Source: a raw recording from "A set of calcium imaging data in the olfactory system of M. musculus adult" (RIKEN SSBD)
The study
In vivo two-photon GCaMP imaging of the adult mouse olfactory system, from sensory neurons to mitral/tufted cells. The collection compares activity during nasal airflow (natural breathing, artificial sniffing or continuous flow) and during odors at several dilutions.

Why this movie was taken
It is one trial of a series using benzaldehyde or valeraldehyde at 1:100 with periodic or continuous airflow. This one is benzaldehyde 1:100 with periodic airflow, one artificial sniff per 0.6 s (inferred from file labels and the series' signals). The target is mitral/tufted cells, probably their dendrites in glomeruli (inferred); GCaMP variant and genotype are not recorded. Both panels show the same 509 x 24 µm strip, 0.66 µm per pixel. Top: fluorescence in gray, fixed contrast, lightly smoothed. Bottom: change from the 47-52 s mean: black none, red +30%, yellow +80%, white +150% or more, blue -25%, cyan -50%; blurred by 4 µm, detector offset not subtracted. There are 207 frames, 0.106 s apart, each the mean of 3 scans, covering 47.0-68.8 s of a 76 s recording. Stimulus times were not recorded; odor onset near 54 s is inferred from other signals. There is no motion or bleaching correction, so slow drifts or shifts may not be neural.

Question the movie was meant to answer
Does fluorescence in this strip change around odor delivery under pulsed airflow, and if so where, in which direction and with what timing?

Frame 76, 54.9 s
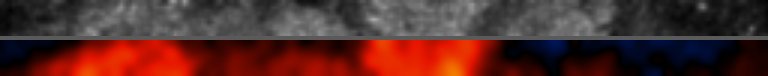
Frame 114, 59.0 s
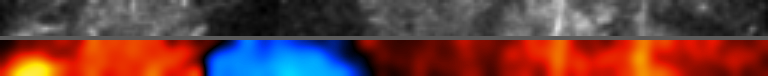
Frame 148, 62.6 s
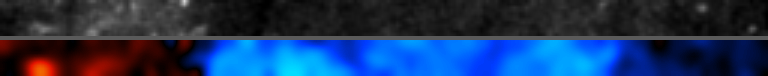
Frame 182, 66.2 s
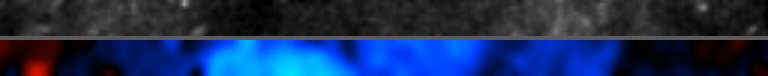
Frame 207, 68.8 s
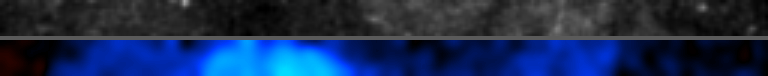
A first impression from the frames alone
An airflow-responsive glomerular domain is shut off within its first odor cycle and stays off for at least 13 s. Seen: calcium reaches only the usual 15% on the first pulse, is about 17% below mean within half a second, and later sits 35-45% below with only a few percent of sniff ripple. It stays low after the excited neighbours have quietened. The fall is so quick that input probably failed or was overridden within one pulse. The first rise may be airflow alone. However, the notes report over 50% brightening before suppression under continuous airflow, which suggests brief odor excitation. Inference: candidates are depolarisation block of very strongly driven sensory axons, presynaptic inhibition, or lateral inhibition. Outlasting its neighbours argues against inhibition from those neighbours alone.

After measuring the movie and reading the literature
One smell silences an air-sensing spot for seconds
In one imaged field of a mouse olfactory bulb, a patch that normally pulses with every artificial sniff goes nearly silent after the first whiff of strong benzaldehyde in all four trials, and stays silent for about seven seconds or more after the smell ends; why is not known.

Seen: in one field of apparently one mouse, a domain between the outer and central glomeruli is shut off in 4 of 4 benzaldehyde trials and 0 of 2 valeraldehyde trials. Untested: the cause. No movie here measures sensory axons, glutamate, lower concentrations or GABA block.

Before odor this is the most airflow-responsive part of the strip, swinging about 20% with each artificial sniff. At about 54.9 s it gives one airflow-sized peak, decays and does not answer the second pulse. From 55.6 s to the end it never returns to its lowest pre-odor trough. After odor its ripple is 0-5% of normal in both pulsed trials. The silent level of S2 is the same in all four trials (0.050-0.055) despite a twofold difference in starting level, so I infer near-silence.

Several measurements limit the story. The fall is not faster than an ordinary inter-sniff decay. The silence is not confined to this domain: after pulsed odor, central and right also fall by 30-38% and lose most of their ripple for a time. This domain is the deepest and longest case. In continuous airflow, neighbours leave suppression by 62.5-64.2 s while it remains low to about 68.5 s.

The first continuous-airflow pulse raises the domain by 57-76%, and the domain appears to respond first. That suggested high affinity followed by depolarization block. The test across trials weakened this. The lead is clear in only 1 of 4 benzaldehyde trials and also occurs with valeraldehyde in 2 of 2, where the cycle at the switch is shortened. The switch may therefore deliver a flow step that this airflow-sensitive domain reports. The first odor peak does not clearly exceed ordinary airflow peaks.

Block or extreme adaptation of sensory neurons remains the leading single candidate (35%), because odor and airflow responses vanish together. Receptor inhibition, inhibition within the glomerulus, and lateral or shared inhibition each get about 20%. Blurring, averaging and offset cannot make the drop; the excerpt only hides when pulsed trials recover.

Nearest opened paper: PMC8059884, which reports biphasic glomerular signals and M/T suppression with reduced glutamate. What may be new is the loss of airflow responsiveness for seconds after odor, in 2 of 2 pulsed trials. The likely source paper could not be read and may plot these traces.

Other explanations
1. Direct receptor inhibition by benzaldehyde, about 20% (raised). FOR: removes basal and airflow firing until washout; the first excitation could be the flow step at the switch. AGAINST: 57-76% rise in both continuous trials, if any of it is odor-driven.

2. Inhibition within the glomerulus (presynaptic GABA-B/dopamine or periglomerular), about 20%. FOR: PMC11908152 models sensitive M/T glomeruli losing response at high concentration through bulb inhibition. AGAINST: about 7 s of near-total silence after odor needs a lasting source.

3. Lateral or shared inhibition, about 20% (raised). FOR: neighbours rise within about 0.1 s; central and right are also depressed after odor; valeraldehyde gives a mild dip while the right glomerulus is excited. AGAINST: in continuous trials neighbours drop below +10% by about 61 s and leave suppression by 62.5-64.2 s, yet the domain stays below -10% to 68.3-68.6 s (central in Bz96 later drifts above +10%). A source outside the 24 µm strip cannot be excluded.

4. M/T postsynaptic block, under 5%: high calcium would be expected.

5. Artefact, under 3%. Averaging three scans and 4 µm blur could hide events shorter than 0.1 s and smear edges, but cannot create a seconds-long odor-specific drop also present in the gray panel. The excerpt (47-68.8 s) hides recovery in the pulsed trials. Unsubtracted offset makes dF/F too small, not too large. Axial drift: unlikely, neighbours and the domain recover in continuous trials.

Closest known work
Nearest opened: PMC8059884 (passages). Same: M/T glomeruli; 3.5% of glomerulus-odor pairs give biphasic excitation and suppression in glutamate, and M/T suppression often comes with reduced glutamate, attributed possibly to sensory adaptation, receptor inhibition or loss of external-tufted drive. Left as new: near-complete loss of the airflow response in one domain for seconds after odor (2 of 2 pulsed trials) and a common floor (4 of 4), subject to the unread source paper.

Others:
- PMC11908152 (opened, passages): sensitive M/T glomeruli lose response at high concentration, by bulb inhibition; stated not to be rapid adaptation.
- Lecoq, Tiret and Charpak 2009, PMC6666444 (not readable; title and citations only): peripheral adaptation at high concentration in glomeruli.
- PMC13116878 (opened, passages): basal glomerular activity partly from airflow-evoked sensory firing, permitting graded decreases.
- PMC5890244 (opened, passages): benzaldehyde is an M72 ligand; sister M/T cells excited or inhibited.
- PMC7335155 (opened, passages): antagonism in sensory neurons; mixtures.
- PMC4585128 (abstract only): habituation after 30 s odor reflects reduced input.

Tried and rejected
- Early response as evidence for high benzaldehyde affinity: downgraded after testing valeraldehyde and pulsed onsets.
- The first-draft claim that the right glomerulus's shared airflow phase rules out a mechanical cause: withdrawn, because the domain also leads it at the valeraldehyde switch.
- Unusually fast fall: rejected.
- Half-max latency: biased by the domain's truncated pulse; replaced by fixed thresholds, giving smaller leads.
- Bz99 exponential fit started on the previous airflow peak (tau 1.2-1.3 s): discarded.
- Drift: phase correlation gave median shift 0, but its 5th percentile was about -50 px horizontally in Bz99 and Bz98. I read this as mis-registration when the bright pattern changes (inference), since static bright spots stay put in the frames viewed.
- Clipping and repeated frames: not found.

